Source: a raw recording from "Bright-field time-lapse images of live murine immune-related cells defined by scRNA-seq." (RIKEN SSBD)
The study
The depositors filmed single live mouse cells in bright field, then isolated each with an automated cell picker and profiled it by single-cell RNA sequencing, which gave its type. One set covers three cell lines (T cell, leukemia, hematopoietic progenitor); the other covers primary blood CD4+ T, CD8+ T and B cells.

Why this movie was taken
It is one recording of many in a collection pairing live-cell images with sequencing-defined types, and was not chosen for any event. This cell was typed as the hematopoietic progenitor line; the three lines were apparently imaged as a mixture (inferred from the file name). Greyscale transmitted light, Nikon Ti2-E inverted microscope, 20x objective, one focal plane, no fluorescent marker; brightness is optical contrast and depends on focus. 30 frames, 1 min apart, 0 to 29 min. The field is 32 x 32 µm, enlarged 4x (0.08 µm per pixel as shown), with fixed contrast and no averaging. The crop appears re-centred on the cell, so travel across the dish cannot be read. No treatment or stimulus is recorded; medium, temperature and substrate are unknown.

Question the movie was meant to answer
None is stated for this movie; a neutral one is what, if anything, changes in the cell's outline, size and internal texture over 29 min?

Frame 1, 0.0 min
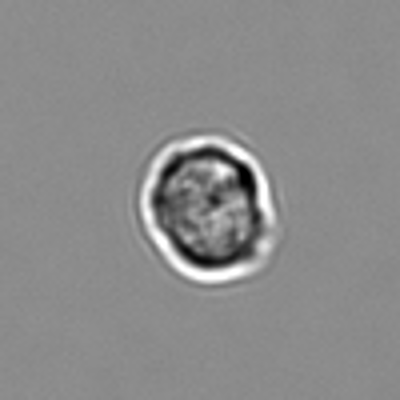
This is a single mouse hematopoietic progenitor-line cell, typed afterwards by its own RNA. In other work, such blast-like cells carry a large nucleus in a thin shell of cytoplasm, and their shape is set by an actomyosin cortex under the plasma membrane. Cortical tension pulls the cell round, while local actin polymerisation, or pressure pushing membrane off a weakened cortex, makes ruffles and blebs that can form and withdraw within a minute or two. The recording asks how far outline, size and internal texture change over 29 min with no recorded stimulus; at one frame per minute, the fastest protrusions will be undersampled.

The cell now looks intact and only loosely attached, if at all: it is compact, roughly 10.5 by 12 µm to the outside of its strongly refracting edge, with no flattened lamella. It is not at rest as a perfect sphere, because its margin is gently faceted and one flank breaks the even rim with a small, faint bulge, probably a bleb or short ruffle. The mottled interior is likely nucleus overlapped by organelles, but without a label no nuclear border can be assigned, and the dark central spot could be a nucleolus, granule or vesicle. One frame cannot show whether the bulge is growing or retracting.

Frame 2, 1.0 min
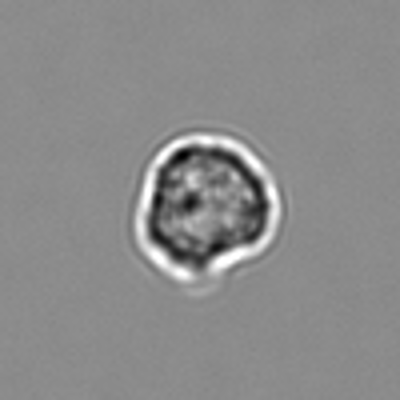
The cell is actively remodelling its surface: within one minute the flank that carried the small bulge has smoothed into an even rim, and a faint, rounded cap now projects from the underside as drawn, beyond a gap in the refracting edge. The margin beside this cap has flattened and turned slightly inward, so the body tapers toward it, while overall size is little changed.

The simplest reading is that the first bulge withdrew and a second formed about a sixth of the circumference away. The cap's low contrast suggests thin, organelle-poor cytoplasm, as in a bleb or small ruffle; the inward flank beside it could reflect local actomyosin contraction. The alternative is that a loosely attached cell turned, carrying one lasting protrusion round. The dark internal spot did shift, but not in the direction a simple in-plane turn would carry it, so rolling or internal rearrangement remains possible. The mottling has also changed, which fits either, or a small focus shift.

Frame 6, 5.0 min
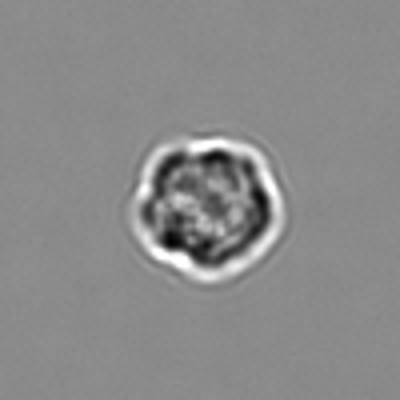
The progenitor keeps remodelling its surface without holding a front. By 2 min the cap underneath is gone and the cell has stretched into a blunt wedge, with one broad end and a notch in the opposite upper flank. By 3 min it has drawn back to a nearly round body with small corners. At 4 min it is squarish with low, faint bulges, and by 5 min several shallow lobes separated by indentations surround it.

Few lobes can be matched from one frame to the next, so most probably last about a minute or less. Several at once argue against the earlier alternative of a single lasting protrusion carried round by a turning cell, although rolling may still add to the change. Uneven cortical tension, with cytoplasm pushed into weaker patches, would explain this, but actin-driven ruffling would look similar here. Projected size shows no sustained trend, so the cell is probably redistributing its volume rather than swelling or shrinking. The internal mottling rearranges too much to follow the dark spot reliably.

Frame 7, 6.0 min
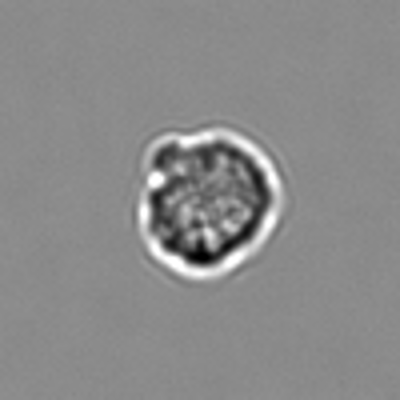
The progenitor has smoothed much of its margin while keeping one lobe, which now stands out more sharply. The shallow lobe on the left flank has drawn back and the indentation below it has largely filled out, leaving a more even curve. The upper-left lobe, however, was already bounded by two weak notches at 5 min and now appears narrower between deeper ones, so it probably lasted at least a minute, longer than most earlier lobes.

Local actomyosin contraction at the lobe's base, with cytoplasm held in the pocket between, would explain the pinched look; a fold brought into view by slight rolling would look similar. The intense round spot in the left notch sits where a fainter bright point lay before, so it may be light focused by the deepening cleft, although a refractile vesicle or granule cannot be excluded. Projected size is little changed, consistent with redistribution of volume. The interior is again re-patterned, with no structure securely traceable.

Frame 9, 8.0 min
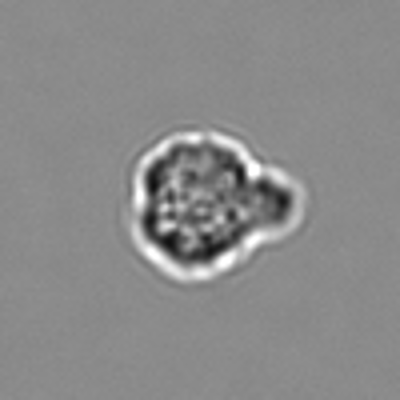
The progenitor has pushed out its largest protrusion so far, moving cytoplasm into one broad lobe on its right flank. At 7 min the pinched upper-left lobe had already gone, leaving a flattened upper margin, a corner at the upper right and only a shallow bulge on the right. By 8 min the corner has smoothed, and a rounded lobe about 4 µm long stands beyond a constricted base.

The lobe looks smoother than the mottled body and has a dimmer rim, suggesting thin cytoplasm with few large organelles. Pressure driving membrane and cytoplasm through a weakened cortical patch would fit this speed and shape; an actin-driven pseudopod, or a lobe rolled into profile, remains possible. Total projected area has risen by about a tenth, roughly what a lobe of this size adds. Cytoplasm may have come from a body that thinned along the viewing axis, but projected area cannot show that. An intense spot again marks a cleft at a lobe's base, which favours focused light over a vesicle. One frame cannot show whether polarity will persist.

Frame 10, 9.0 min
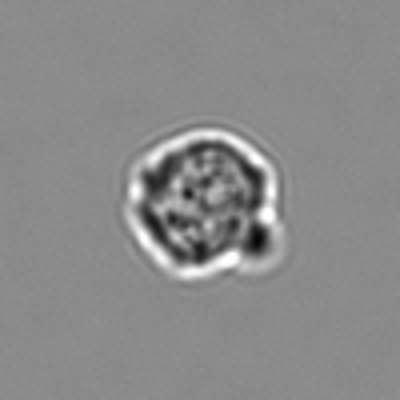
The progenitor has drawn most of the large lobe back into its body, so the brief polarity did not develop into a stable front. The body has widened from a narrow oval to a nearly round, faceted outline, as expected if cortical contraction returned cytoplasm from the lobe. What projects now is a smaller, rounder knob, roughly 2–3 µm long, on the lower right flank between two intense clefts.

The knob may be a new bleb beside the retracting lobe, or the lobe's remnant shifted along the margin; one-minute sampling cannot separate them. Simple in-plane turning of the whole cell is less likely, because the straight lower-left margin and the left rim's bright spot stayed in place. The knob's faint rim and lack of mottling suggest cytoplasm with few large organelles, but its very dark core may be an optical effect of a small rounded bleb, so it need not mean dense contents. The mottling has changed again without a traceable organelle.

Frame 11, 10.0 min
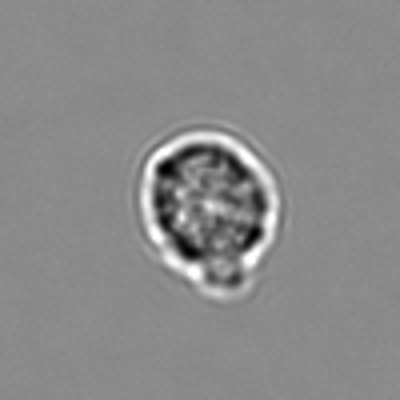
The progenitor now has a single blunt protrusion on an otherwise smoother, more compact body. The knob on the lower right flank at 9 min is gone from that site, where the rim is now continuous, and a lobe about 2–3 µm long projects from the underside, roughly 40° further round. Since 8 min the main projection has moved in the same sense each minute. A bulge could be travelling along the cortex, with membrane detaching ahead and a contractile cortex re-forming behind, as in the circling blebs of some other rounded cells. Separate blebs, or turning of the whole cell, would look similar.

Turning is less easily dismissed than at 9 min, because the left corner also seems to have shifted the same way, though by less. The lobe's wider opening and grey, mottled contents suggest cytoplasm continuous with the body. The earlier knob's very dark core has not persisted, which fits an optical effect. The interior still offers no secure landmark to test rotation.

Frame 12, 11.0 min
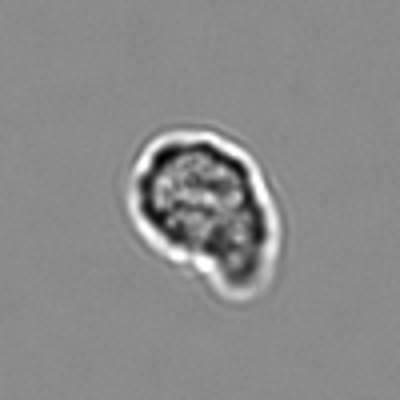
The progenitor has widened its protrusion instead of withdrawing it, drawing the body into a comma shape. The cleft on the lobe's right side has opened, so the right flank now runs smoothly into the lobe, while the left cleft persists as a sharp inward bend. Mottled material now extends into the lobe, so cytoplasm, probably with small organelles, seems to be following the membrane outward. A relaxed cortex on the right with contraction kept at the left cleft would explain this asymmetry; actin-driven extension remains possible.

The lobe's tip now lies slightly back toward the right flank, so the steady circling suggested at 10 min has not continued. A travelling bulge is therefore less supported, though this could also be a new lobe merging with the old one.

Opposite the lobe, the margin is broad and gently scalloped, and the body has narrowed, again consistent with redistribution of volume. A rounder mottled zone there could include the nucleus, but its border is not secure.

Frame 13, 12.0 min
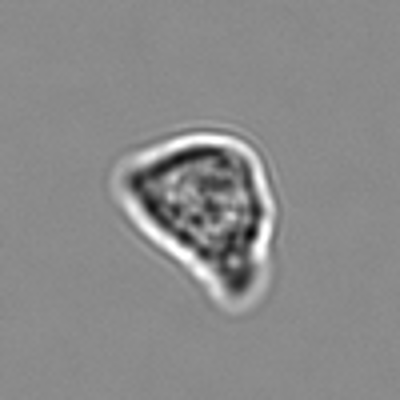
The progenitor is now pushing out at two sites at once, which turns its comma shape into a rough triangle. The lower lobe has kept its place for a third frame, making it one of the longest-lived so far, but it has narrowed and its tip has advanced by roughly 1 µm. A new pointed corner extends from the left flank, while the scalloped upper-left shoulder has drawn inward. The lower tip held its position as the left corner formed, so in-plane turning cannot explain this change.

The left cleft has opened into a nearly straight margin between the tips, while a new bend constricts the lobe's right side. Contraction has therefore probably relaxed at one side of the neck and strengthened at the other. The straight margin suggests tension between the tips, perhaps with weak attachment there, though adhesion is not visible.

A pale round spot in the lobe stayed almost still as the tip advanced. It may be the same vesicle or granule, but two frames cannot confirm this.

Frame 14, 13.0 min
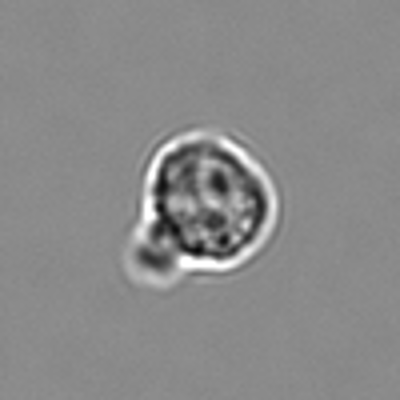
The progenitor has rounded its main body and concentrated its protrusion into a single necked lobe. Both corners of the triangle are gone, and a lobe about 3–4 µm long now projects from the lower-left flank, midway between their former sites. That stretch of margin was straight at 12 min, so any tension or weak attachment there did not last.

The body's dark margin continues across the base of the lobe, as expected if membrane lifted off a cortex that stayed behind, which favours a bleb. A lobe lying at another height and overlapping the body edge could look the same. The old lower lobe may instead have shifted round with its pale spot, since a similar spot sits near the new base, but the match is insecure.

Inside, two dark patches now stand out, one ringed by a paler zone. They could be nucleoli, but rounding or a slight focus change could also have altered their contrast.

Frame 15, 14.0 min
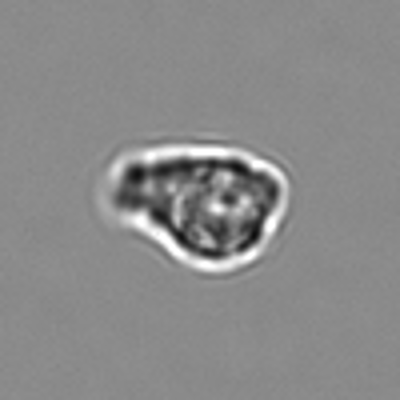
The progenitor has turned its necked lobe into a broad extension of the body, stretching to roughly 15 µm along one axis. The dark margin that crossed the lobe's base at 13 min has gone, and mottled cytoplasm with two pale spots now runs through the wide neck. If the lobe began as a bleb, the cortex left at its base has probably broken down; a lobe moving into the body's focal plane would look similar. The tip's rim is still faint, suggesting a thin or out-of-focus edge.

The upper margin has flattened as the body narrowed, again consistent with cytoplasm being redistributed. The lobe now lies on the left flank, so the main projection has shifted about half a turn in one sense since 8 min, despite its pause. That revives the travelling bulge doubted at 11 min, although turning or successive lobes remain possible.

A pale arc bounds the rounder mottled zone beside the neck. It may be the nuclear edge, left behind as cytoplasm advanced, but a remnant cortex or fold could look alike.

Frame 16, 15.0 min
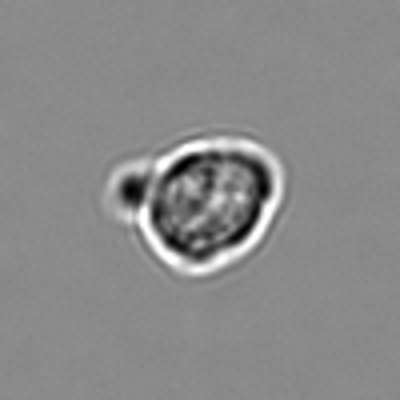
The progenitor has pulled most of its extension back into a rounder body, leaving a knob about 3 µm long on the left flank. Mottled cytoplasm that ran through the neck at 14 min no longer does, and the upper margin has bowed outward. Cortical contraction squeezing cytoplasm back would explain both. A blunt point on the underside shows the tension is still uneven.

A margin again crosses the lobe's base, though fainter than elsewhere. A cortex or constriction may have re-formed there, but its loss and return within two minutes also suits a lobe moving in height and overlapping the body, so the cortical breakdown proposed at 14 min is less secure. The knob's dark core resembles the one at 9 min and is probably optical; its connection to the body cannot be resolved.

The lobe kept its place, so circling did not continue over this minute. The pale arc has vanished, leaving its reading as a nuclear edge unsupported.

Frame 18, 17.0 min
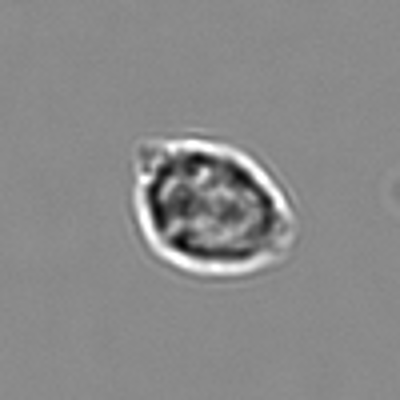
The progenitor has given up its single knob and drawn itself into a lemon shape with a small, faint cap at each end. At 16 min the knob had shortened and the body was angular, with a new corner at the top, so cytoplasm was probably being pulled back under uneven cortical tension. By 17 min these corners had smoothed away and the body had elongated from upper left to lower right, suggesting stronger contraction around its waist and yielding poles.

The upper-left cap could be the knob's remnant, shifted further in the earlier circling sense, or a new protrusion. The opposite cap, however, needs a second site, so one travelling bulge cannot explain the whole pattern. The body's dark margin runs beneath both caps, which fits membrane lifted off a remaining cortex, although ruffles at another height would look similar. The upper-left cap's fine specks may be crumpled membrane or small organelles.

Two dark internal patches are visible in both 16 and 17 min, at roughly similar spacing; they may be nucleoli, but their identity remains insecure.

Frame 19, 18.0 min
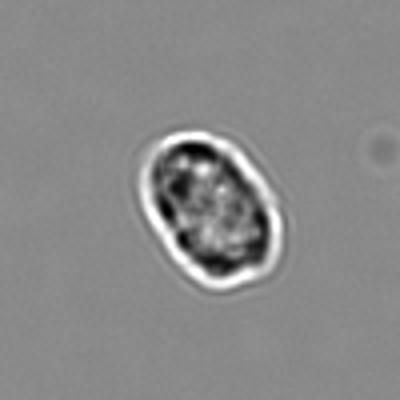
The progenitor has absorbed both polar caps without rounding up, settling into a smooth oval roughly 14 µm long with an almost continuous refracting rim. The upper-left cap and its specks are gone, which favours a short-lived bleb or ruffle that was pulled back. At the lower right, a shallow bulge now lies between a kink in the flank and a notch underneath. This could be the other cap filled with cytoplasm or newly yielding cortex. Losing the caps while keeping the elongation suggests tension evening out locally while the flanks stay constricted.

The long axis has also steepened by about 25°. A left-hand dark patch moved in roughly the sense expected of turning, but the brightest internal spot hardly moved, so rotation alone is a poor fit and remodelling probably contributed.

The left dark patch persists, while its partner has faded into smaller patches. That leaves the pair of nucleoli suggested earlier less secure, although rolling or a slight focus shift could also blur one.

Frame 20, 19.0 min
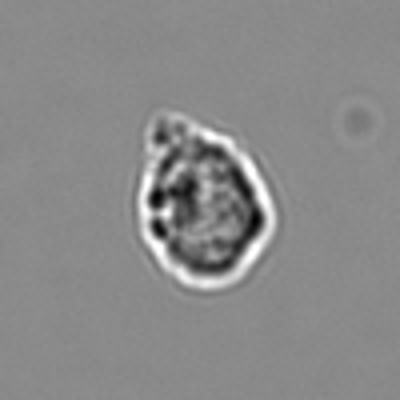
The progenitor has protruded again at its upper-left pole, raising a pointed cap about 2–3 µm high, so the evening-out of tension suggested at 18 min was brief. A faint, speckled cap stood at this pole at 17 min and was absorbed a minute later; its return suggests a locally weak cortex or renewed actin assembly, although rolling could bring another ruffle into view.

The dark body margin persists under the cap's left part but gives way to grey material farther right, so cytoplasm may be entering through a gap in the cortex. The cap's dark specks could be small organelles or membrane folds. Meanwhile, the opposite end has lost its bulge and notch and the right flank has formed a blunt corner, again consistent with redistribution of volume.

A bright point now joins the left rim between two dark patches resembling a pair already there at 18 min. With no obvious outer notch, it could be a shallow fold or refractile vesicle. The left internal dark patch persists but has spread, so calling it a nucleolus remains insecure.

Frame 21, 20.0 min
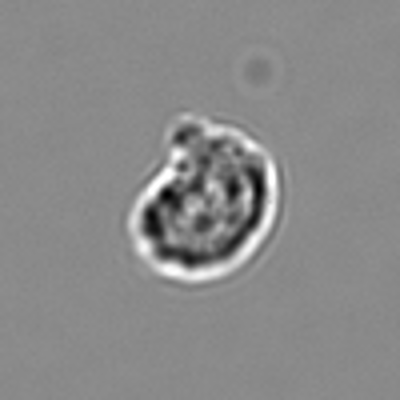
The progenitor has kept its upper cap for a second minute but narrowed it into a rounded knob, about 3 µm wide, by pinching its left base. A sharp inward bend with an intense spot now marks that side, while the opposite shoulder has broadened. The dark margin that partly ran beneath the cap at 19 min is gone, and grey, speckled material joins knob and body. This extends the suggested gap in the cortex, with cytoplasm and perhaps small organelles free to enter, although a change in height could also hide the margin.

The left flank below the bend has straightened and the lower-left end has swelled, while the right corner has rounded off. Contraction beside the knob with yielding elsewhere would redistribute volume this way, as projected size is little changed. Some turning may contribute, since the knob and the dark pair on the left rim shifted in the same sense, but the changed outline requires remodelling too.

The bright point between that pair has vanished, favouring a transient fold over a lasting vesicle. The left internal patch cannot be followed among several new ones, weakening the nucleolus reading further.

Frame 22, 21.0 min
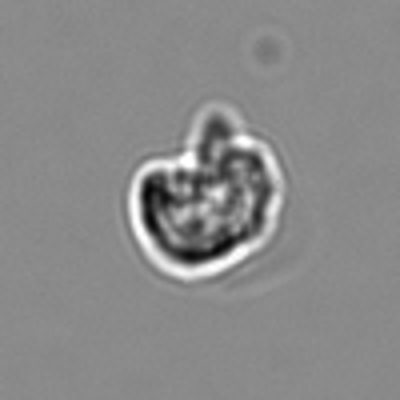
The progenitor has extended its upper knob into a tapered lobe about 4 µm long, which has now persisted since 19 min, making it one of the longest-lived protrusions so far. A second sharp cleft has formed on its right base, so contraction probably now acts on both sides of the neck. Grey and dark material still runs between them, suggesting cytoplasm remains continuous with the body; the lobe's specks have merged into a dark core that may be optical.

In-plane turning is better supported here than in most earlier intervals. The lobe, the straight flank beside it, the swollen left end and the lower internal dark patch all shifted clockwise, by roughly 20–40°, while a bright spot near the centre barely moved. Turning cannot explain the lobe's growth, the second cleft or the newly angular right flank. The shift also continues an older one: with gaps and pauses, the main protrusion site has gone clockwise from the right flank at 8 min, under the cell and up the left side to the top, most of one circuit.

A very faint arc stands up to about 4 µm beyond the lower-right flank. It could be a thin membrane sheet, but other recordings in this collection contain faint displaced second images of the cell, so the arc is not safe evidence of a protrusion.

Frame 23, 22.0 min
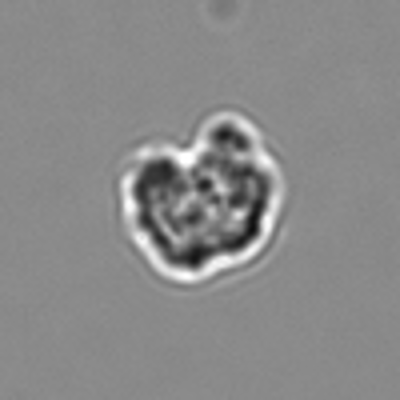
The progenitor is now merging its upper lobe into the body rather than pinching it off. The right basal cleft has opened into a smooth shoulder, while the left cleft and its intense spot have stayed put, so contraction has probably relaxed on only one side of the neck. The lobe is shorter, broader and rounder, and its single dark core has split into two patches above mottled material continuous with the body. These could be small organelles, membrane folds or optical effects.

The left shoulder has bulged into a dimmer-rimmed mound and a shallow notch has formed underneath, so yielding and contraction have also shifted elsewhere. The left cleft, lower internal dark patch and pale streak along the lower-left margin barely moved, so the turning suggested at 21 min did not continue.

The faint outer arc is no longer a separate structure; only a close fringe remains. Its loss within a minute rules out a fixed fringe, but suits a displaced second image of the cell as well as a brief membrane sheet or bleb. The new central dark spot may be a granule or vesicle.

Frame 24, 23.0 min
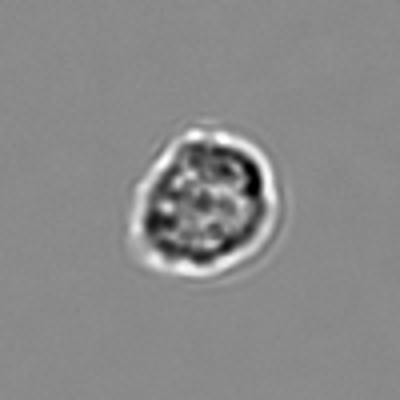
The progenitor has finished taking its upper lobe back into the body and drawn itself into one of its most compact shapes of recent minutes, a blunt oval of about 11 by 13 µm. The lobe was seen from 19 to 22 min, so it outlasted most others but still did not become a stable front. The left cleft and its intense spot have vanished, leaving a nearly straight upper-left margin, and the notch underneath has filled out. More even cortical tension would explain this. The modest fall in projected area need not mean volume loss, because a rounding cell can thicken along the viewing axis.

Rounding is incomplete: the rim is interrupted at the top, where a faint arc lies just outside, and blurred at the lower left. These could be new thin blebs or ruffles, but fringes or out-of-focus edges are possible. The pale streak is gone and the sharp central spot has no secure match, so it remains unidentified; the very dark upper-right crescent may be optical.

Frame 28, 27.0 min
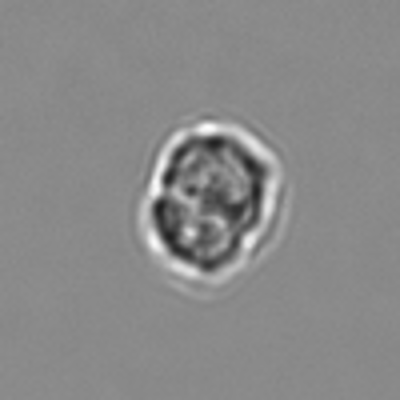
The progenitor has not kept the compact shape seen at 23 min; it has cycled through several shapes and is now notched at two opposing sites. It became angular at 24 min, with weak rim at several corners, then a smooth-sided triangle at 25 min, a compact, gently oval body at 26 min, and a 13 µm-long oval with a left notch and a lower-right cleft by 27 min. Cortical tension probably evens out for about a minute before becoming patchy again.

At 25 min a faint arc stood about 2–3 µm beyond the right flank, meeting a rim gap at the lower right; by 26 min it was close to the rim, and at 27 min faint arcs lie outside both the right flank and the underside while the cell's own rim has lost contrast. Thin blebs or membrane sheets could do this. However, an arc shaped like part of a cell outline, alongside a weaker rim, also fits a faint displaced second image of the cell, as seen plainly in other recordings of this collection, so these arcs and the rim gap are weak evidence for protrusion. The rim is indented near that gap at 26 min and more deeply at 27 min, so contraction may have strengthened there, though an overlapping image could exaggerate it.

The paired notches resemble a furrow, but one frame without recognisable chromosomes does not show division, and earlier clefts relaxed. The rounder upper zone could include the nucleus, but has no secure border.

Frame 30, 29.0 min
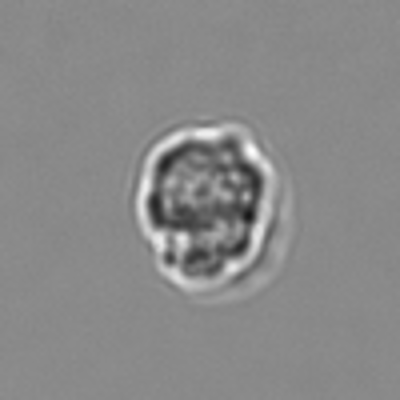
The progenitor has released the paired constriction of 27 min and begun indenting elsewhere, so the furrow-like shape was transient and division is not supported. By 28 min both notches had opened into a smoother oval, and by 29 min new clefts mark the upper right and lower left. A dark band runs inward from the latter, perhaps cortex at a lobe's base or the edge of the rounder upper zone. A central dark spot there persists from 28 min, possibly a nucleolus.

A faint arc lies up to 2–3 µm beyond the lower-right flank at 28 min, below a weak stretch of rim, and becomes a broader crescent reaching underneath by 29 min. It could be a thin bleb or membrane sheet outside a re-forming cortex. Its cell-like curvature, and a cell rim weaker at 29 min than in most earlier frames, equally suit a faint displaced second image of the cell, which would also blur the interior. Membrane, cortex and nucleolus readings here are therefore insecure.

The movie ends without a stable front. The final outline, roughly 11 by 14 µm, compares with 10.5 by 12 µm at the start, a modest difference within the range the cell passed through as it changed shape, so lasting growth or swelling is not shown.

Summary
This progenitor-line cell behaves as a soft body under a contractile actomyosin cortex. Patchy contraction or cortical weakening probably pushes cytoplasm into blebs or lobes, and re-formed cortex then pulls it back; actin polymerisation may also contribute. At 0 min the cell was compact with one small bulge. Through 7 min shallow lobes came and went, mostly within about a minute. A large lobe formed at 8 min and was mostly withdrawn by 9 min. Protrusion then shifted clockwise, from the underside at 10 min to the left flank at 14 min, when the body stretched to about 15 µm. The extension had largely retracted by 15 min, and by 17 min a faint cap stood at each end. An upper lobe seen from 19 to 22 min moved further clockwise and was absorbed by 23 min. The cell then alternated between rounded and angular forms, with opposing notches at 27 min that opened by 28 min. No stable front or division appeared.

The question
The movie answers this partly. The outline clearly changed throughout: compare 0 min with the knob at 9 min, the extension at 14 min, the necked lobe at 20 min and the clefts at 29 min.

Size shows no secure lasting change. To the outer rim, the cell measured about 10.5 by 12 µm at the start and 11 by 14 µm at the end. Projected area varied by up to about a quarter, highest when a large lobe stood out, and any slight net rise is within that variation and complicated by the faint late arcs; volume cannot be read.

The mottling changed repeatedly, too fast at one frame per minute for its rotation to be followed. Rolling, focus and organelle movement cannot be separated, and no nucleus or organelle was securely identified.

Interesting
1. From 8 to 22 min the main protrusion site went clockwise through about 290°, from the right flank, under the cell, up the left side and to the upper right. It paused at 11 to 12 and 14 to 16 min, and was interrupted by two-ended shapes and a smooth oval at 18 min. A bulge may travel along the cortex, or each retraction may favour a new protrusion beside it. Confidence in the drift is fair, but in its cause low, because turning or successive lobes could look similar. Membrane and F-actin markers plus a nuclear landmark, filmed in 3D every few seconds, would separate these.

2. Faint arcs appeared beyond the right or lower-right flank at 21 and from 25 to 29 min. They could be thin blebs or sheets, but other cells in this collection show unmistakable faint, displaced second images, and this cell's rim lost contrast at 27 and 29 min. A superimposed second image is therefore at least as likely, and the arcs should not be counted as protrusions. Checking the uncropped, unstitched exposures, or a membrane dye, would settle this.

3. At 14 min a rounder mottled zone stayed in the body while cytoplasm filled the lobe. It could be a nucleus too large or stiff to enter, which would limit lasting polarity. Confidence is low, since its pale border vanished by 15 min. A live DNA dye would test its identity, and confinement or adhesive substrates could test whether polarity then stabilises.

